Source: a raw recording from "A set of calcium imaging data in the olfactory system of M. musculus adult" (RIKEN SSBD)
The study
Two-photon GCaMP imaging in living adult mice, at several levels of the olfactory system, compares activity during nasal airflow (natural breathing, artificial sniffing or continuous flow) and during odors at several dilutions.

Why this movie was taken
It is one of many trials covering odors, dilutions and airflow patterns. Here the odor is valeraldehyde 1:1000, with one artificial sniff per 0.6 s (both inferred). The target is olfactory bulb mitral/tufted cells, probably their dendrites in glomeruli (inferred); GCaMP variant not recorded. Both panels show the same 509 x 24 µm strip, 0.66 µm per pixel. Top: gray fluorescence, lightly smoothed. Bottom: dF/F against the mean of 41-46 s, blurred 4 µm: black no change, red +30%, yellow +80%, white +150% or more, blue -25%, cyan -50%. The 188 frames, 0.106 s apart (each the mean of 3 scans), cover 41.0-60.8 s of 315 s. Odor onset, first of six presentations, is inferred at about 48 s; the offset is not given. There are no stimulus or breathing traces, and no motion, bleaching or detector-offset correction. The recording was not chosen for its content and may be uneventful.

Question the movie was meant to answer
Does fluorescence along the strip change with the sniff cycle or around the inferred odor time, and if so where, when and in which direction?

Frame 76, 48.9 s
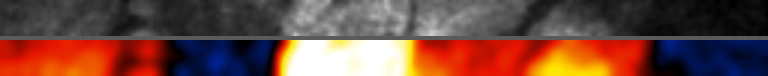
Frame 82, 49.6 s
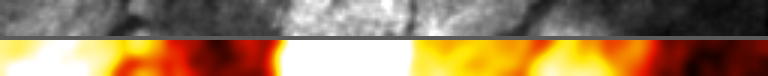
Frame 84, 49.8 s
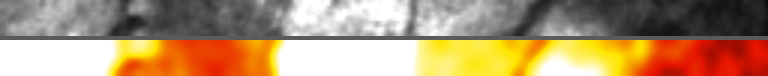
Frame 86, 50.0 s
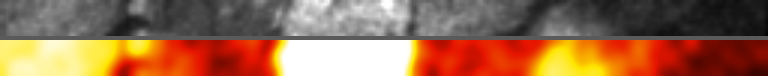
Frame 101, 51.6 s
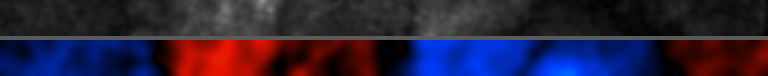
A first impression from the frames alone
A border band follows the second glomerulus during airflow but the far-end glomerulus during and after odor. Before odor (41.1, 41.4, 44.8 s) the second domain's airflow cycle extends right across this band. At 48.9 s the band rises with the far end while the rest of the second glomerulus is slightly below baseline. At 51.2-52.2 s it is low with the far end while the second is raised, so the second domain looks about 20 µm narrower. The band largely rejoins the second by about 53.4-54.6 s. The earlier notes treat the border as fixed. In this movie it depends on the stimulus, which would fit intermingled tufts of two glomeruli or juxtaglomerular cells driven by both. That explanation is inference. Scattered light or out-of-focus dendrites could also mix the signals.

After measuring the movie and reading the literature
Spots between two smell units keep own rhythm
Two cell-sized spots between two smell-processing units seemed to side with one unit during air puffs and the other around an odor, but their signals cannot be a fixed blend of the two, so they probably have a response of their own.

What cannot be tested here comes first: there is no z-stack, sparse label, cell-type marker, stimulus trace or repeat presentation, so the identity of the cells, their parent glomerulus and the cause are unknown. The evidence is two spots in one field, in two recordings with one odor presentation each.

Between the far-end glomerulus and the second glomerulus lies a strip 20-30 µm wide with two bright, soma-sized spots and a dark gap. The first reader saw it side with the second glomerulus during airflow and the far end during and after odor. Frame by frame this is visible: sniff modulation stops near 80 µm, while the post-odor dip extends to about 110 µm. Lateral tissue shift was no more than half a pixel.

A border changing sides is not what the traces show. Sniff locking continues in the spots during the dip, 0.12±0.01 and 0.20±0.02 at 51.2-53.0 s; only their slow level is low. That level is lower than the far end could give even with the largest weight its odor response permits. The excess is -0.17 and -0.25 in the periodic recording and -0.16 and -0.15 in the continuous one, intervals excluding zero, under three display gammas. So 2 of 2 spots in 2 of 2 recordings fail a fixed blend. In the one recording with sniffs, the second glomerulus's modulation halves after odor while the spots keep or increase theirs; their ratio to it rises from 0.64 to 1.2-1.3 and from 1.27 to 3.1-3.2, against 0.82 to 0.93-0.95 in a control region.

Several results limit this. The right part of the band shows the excess dip in only one of two recordings. In continuous airflow spot B's mixture fit is within its noise null, and another border leaves an equally large residual. The noise null itself is too strict, as a core control also fails it. Slow decay belongs to spot A, and its phase lag is not stable. The dark gap shares part of the signal, so some of it is diffuse light.

I infer local elements driven by airflow and valeraldehyde, perhaps cells of a glomerulus mostly out of plane, about 40%. Cells wired to both neighbours are not excluded. Smoothing and averaging can blur neighbours together but cannot produce a dip below both.

The nearest paper opened, PMC3578271, describes a narrow shell of breathing-locked cells around glomeruli. PMC6597857 shows sister tufted cells with differing inhalation dynamics. What remains new is one descriptive example. The source paper could not be read.

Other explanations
Fixed optical mix of the two neighbours as the whole explanation: about 5%. For: many epochs lie between the neighbours, the gap cycles too, and mixing R2 is high. Against: excess dip and changing sniff ratio. Scatter surely contributes.

Juxtaglomerular or external tufted cells of the far-end glomerulus with their own kinetics: about 25%. For: spot A's slower odor response; low-passing far raises R2 to 0.939 and 0.972. Against: sniff amplitude four times far's; dip residual remains -0.24 in periodic; B gains nothing.

Cells or tufts driven by both neighbours (first reader): about 15%. For: both drives are present. Against: the dip exceeds both neighbours and sniffing dissociates from core; but a nonlinear or inhibited dual-input cell could do this, so it is not excluded. Airflow modulates most domains, so sniff locking names no parent.

Light from other in-strip glomeruli: low. Six-domain non-negative mixes still miss (A 0.898, B 0.865 in periodic), though the 5th domain has a similar dip and late sniffing.

Different-depth light: a diffuse out-of-focus source is compatible with the gap results and overlaps with my leading reading.

Motion or focus: about 5%. Lateral shift at most 0.5 px; axial movement cannot be tested.

Display, smoothing, 3-scan averaging or excerpting: smoothing and averaging are linear and could blur neighbours into the band, but cannot make a deeper dip than both. Gamma was varied without changing the result. Clipping in this region is negligible. dF/F against a single 5 s baseline does exaggerate the moving-border look in the colour panel. One excerpt with one presentation cannot show reproducibility within a recording.

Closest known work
Nearest: PMC3578271 (opened in passages), in vivo juxtaglomerular imaging. About 80% of responding cells lie within 20 µm of the parent glomerulus; background spiking is breathing-locked in 12 of 13 cells; only 8 of 207 cells responded to both of two odors exciting neighbouring glomeruli. Same: border cells with airflow-linked activity and odor responses. Differs: synthetic dyes, no airflow-versus-odor comparison across a border.

PMC6597857 (opened in passages): artificial inhalation, GCaMP6f; sister tufted cells differ; neuropil compared with associated somata; some tufted cells respond to clean air. Differs: 0.25 Hz inhalation, no border band.

PMC7378796 (opened in passages): single tufted cells lock to sniffs. Differs: no borders.

PMC4219419 (opened in passages): tufted and interneuron odor maps. Differs: no airflow comparison.

PMC3610170 (opened in passages): breathing modulation outside odor hotspots, wide-field.

PMC6397951 (opened in passages): glomerulus-specific onset latencies.

PMC5247448, PMC13116878: search results only.

Left as new: one descriptive example, in one field, of two border spots whose post-odor dip and sniff amplitude part from both visible neighbours.

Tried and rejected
Tissue motion: at most 0.5 px laterally (first script failed on a library argument). Fixed two-source mix: rejected for the two spots, not for the right part or spot B's R2 in continuous airflow. Slow kinetics: helps spot A only. Gap subtraction: signals remain. Six-domain mix: incomplete. Other display gammas and cycle-block bootstrap: excess dip stays. Other borders as controls: special in the periodic movie only. A fixed phase lag: dropped, not stable. Limits: smoothed 8-bit display, epochs chosen after seeing the data, and the bootstrap resamples only about 3 post-odor cycles and holds the odor weight fixed.

